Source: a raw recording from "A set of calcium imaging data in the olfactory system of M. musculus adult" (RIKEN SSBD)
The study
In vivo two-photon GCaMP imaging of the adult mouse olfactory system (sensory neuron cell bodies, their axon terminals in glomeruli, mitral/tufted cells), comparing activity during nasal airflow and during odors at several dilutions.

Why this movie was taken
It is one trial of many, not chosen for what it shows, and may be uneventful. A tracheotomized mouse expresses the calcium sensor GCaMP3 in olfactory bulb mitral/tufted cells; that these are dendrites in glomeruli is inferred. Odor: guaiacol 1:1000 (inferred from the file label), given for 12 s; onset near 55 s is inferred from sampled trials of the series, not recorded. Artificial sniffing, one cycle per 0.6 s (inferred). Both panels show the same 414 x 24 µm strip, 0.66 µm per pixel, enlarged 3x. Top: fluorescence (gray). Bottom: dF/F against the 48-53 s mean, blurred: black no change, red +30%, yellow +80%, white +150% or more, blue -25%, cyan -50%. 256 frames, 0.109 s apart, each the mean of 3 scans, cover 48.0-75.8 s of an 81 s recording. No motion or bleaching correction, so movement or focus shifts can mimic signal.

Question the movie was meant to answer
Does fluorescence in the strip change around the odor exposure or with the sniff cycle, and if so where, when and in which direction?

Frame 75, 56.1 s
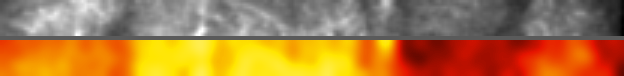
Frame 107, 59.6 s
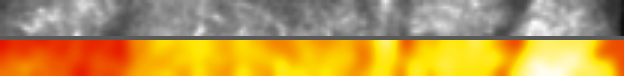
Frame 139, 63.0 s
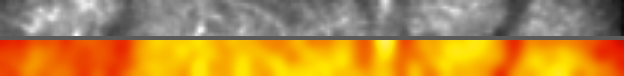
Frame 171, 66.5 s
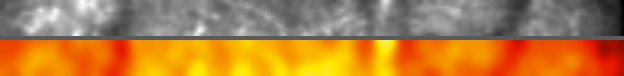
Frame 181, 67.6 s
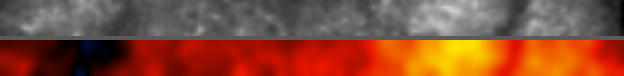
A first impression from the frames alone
Odor recruits two glomeruli half a sniff out of phase with their neighbours. Seen: the far pair was nearly flat before odor. Once recruited, it peaks when the first patch and middle are low, and keeps doing so after odor while its signal decays. Established: mitral/tufted activity can hold glomerulus-specific sniff phases. Inference: long sensory latency, or inhibition timed by the early glomeruli, makes two response groups within about 400 µm. Sniff-locked focus tilt is weak because the pair barely moved before odor, but brightening could expose a small tilt.

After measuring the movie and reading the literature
Two odor-recruited glomeruli pulse opposite to their neighbors
In a mouse smelling guaiacol, two patches of the olfactory bulb that are nearly still in plain air light up slowly and then dim whenever neighboring patches brighten in each sniff, and when the odor ends one of the two briefly brightens as its neighbors fall.

Untested first: inhibition was not measured, sniff rate was not changed, and no structural channel or nerve-terminal recording exists. Everything rests on two patches in one field, one odor, four trials.

Each artificial sniff (0.6 s) makes the first patch (A) and the middle region (B) brighten and dim, in clean air and in odor. Two far patches, D and E, barely take part before odor: in this trial D's rhythm is within noise and E's is small and roughly in phase. Guaiacol lights A and B within a sniff; D and E climb over one to two seconds. Once lit, they pulse half a cycle away from A, 166-180 degrees here and similarly in the three other trials. At A's peak both dip in 52 of 52 established odor cycles and 28 of 28 later post-odor cycles. The observation is confirmed, except that antiphase takes a few sniffs to develop.

Movement is unlikely. Phase does not drift along the strip but jumps at about 262 um. A bright spot near D, also recruited by odor and nearly still before, pulses with A. Lateral sniff shift is about 0.1 um. Axial motion of recruited dendrites is not wholly excluded, since D's rhythm scales with its recruitment. Frame averaging treats all regions alike and cannot invert some of them.

The reader proposed long sensory latency or inhibition timed by early glomeruli. Two tests favor the second, chiefly for D. First, if D and E were delayed copies of A, their waveform would keep its asymmetry; instead it is close to upside down in 8 of 8 region-trials, although each second harmonic is weak and the test assumes a common waveform. Second, when odor ends, A and B miss a peak. D then rises above its three previous maxima in 4 of 4 trials, by 0.034-0.094, where 36 odor cycles never exceeded 0.013; its trough shrinks but does not clearly vanish. An independent OFF response could also give that rise.

Against: E does not overshoot (0 of 4) and keeps about 60% of its dip when B is nearly still. Dip depth does not follow A or B from cycle to cycle during odor. Glutamate imaging elsewhere found little evidence for mitral/tufted suppression by lateral inhibition. Late input therefore remains plausible, especially for E.

The nearest work I opened shows early glomeruli suppressing the output of later ones; different sniff phases of tufted and mitral cells are also known. What may be left as new is a sustained opposite-phase pair with an inverted waveform, and D's rebound. The likely source paper concerns phase coding and could not be read, so even that may be reported there. A skipped sniff during odor, several sniff rates and terminal imaging would decide.

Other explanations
1. Late sensory input or mitral-cell late phase, about 0.3 s behind (about 25% for D, 40% for E). For: diverse latencies and later mitral timing are published; E keeps much of its rhythm at offset. Against: inverted waveform (8/8) and D's rebound (4/4). It survives if late responses have a different shape (slow rise, fast fall) from early ones, because the waveform test assumes a common shape.
2. Independent OFF response of D plus separate phase locking (about 10%). Airflow and odor clearance at the switch are unrecorded. It does not explain the inverted waveform.
3. Sniff-locked movement (about 3%). Lateral sniff shift is about 0.1 um in left and right halves, not absent, and on the right somewhat larger during or after odor than before in three trials. D's modulation per brightness rises from 0.003 to 0.079 in main. S is recruited by odor and nearly still before, yet is in phase, about 20 um from antiphase D. Against this dismissal: D's amplitude over recruited signal is fairly constant (0.10-0.19), and the oscillation map matches the recruitment map (r 0.90-0.97), as axial motion of recruited dendrites would also give. E's ratio is not constant (0.06 to 0.17).
4. Processing or optics (about 2%). Averaging three scans (0.109 s, about 5.5 samples per cycle) blurs all regions alike and cannot invert only some. dF/F was not used. The strip is one plane, so out-of-focus light can add an in-phase part, working against antiphase. Blood absorption should scale with brightness and be present before odor.

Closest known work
Nearest opened: PMC12236928 (preprint, passages): early-activated glomeruli suppress mitral/tufted cells of later-activated glomeruli within a sniff, shown with targeted light. Same: early units restraining late ones. Differs: there late units are mostly suppressed; here they are strongly lit for 12 s with an opposite rhythm. Left as possibly new: a sustained opposite-phase pair with inverted waveform, and D's offset rebound.
PMC7378796 (opened): tufted and mitral cells differ in sniff phase; odor advances mitral timing; inhalation-linked hyperpolarization in putative tufted cells. Differs: single cells, no glomerular pair or offset test. It cites Fukunaga 2012 and 2014 (not opened).
PMC6597857 (opened, passages): artificial inhalation; diverse latencies; suppression rare at slow inhalation.
PMC8059884 (opened, passages): diverse glutamate input; abstract finds little evidence for mitral/tufted suppression by lateral inhibition, against my preferred mechanism.
PMC3610170 (opened, passages): sniff-locked mitral/tufted imaging; no opposite-phase pair in passages read.
PMC6367436, PMC11908152: abstracts only (sparse lateral inhibition; interglomerular normalization).

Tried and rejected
Phase-correlation registration failed and was replaced by gradient regression. A first offset script failed for a missing file, redone in a check. The three-point trough measure at offset is biased by the rebound's hump; replaced by a curvature-controlled fit and a 36-cycle null. Cycle-by-cycle coupling was absent during odor; the post-odor D-A correlation (rho -0.67) is confounded by slow trends and not used, and D-B, E-A and E-B showed none. Fitted gap phases mix with the rebound and are not used. B's post-odor amplitude/(F-F0) is meaningless because F is below F0.

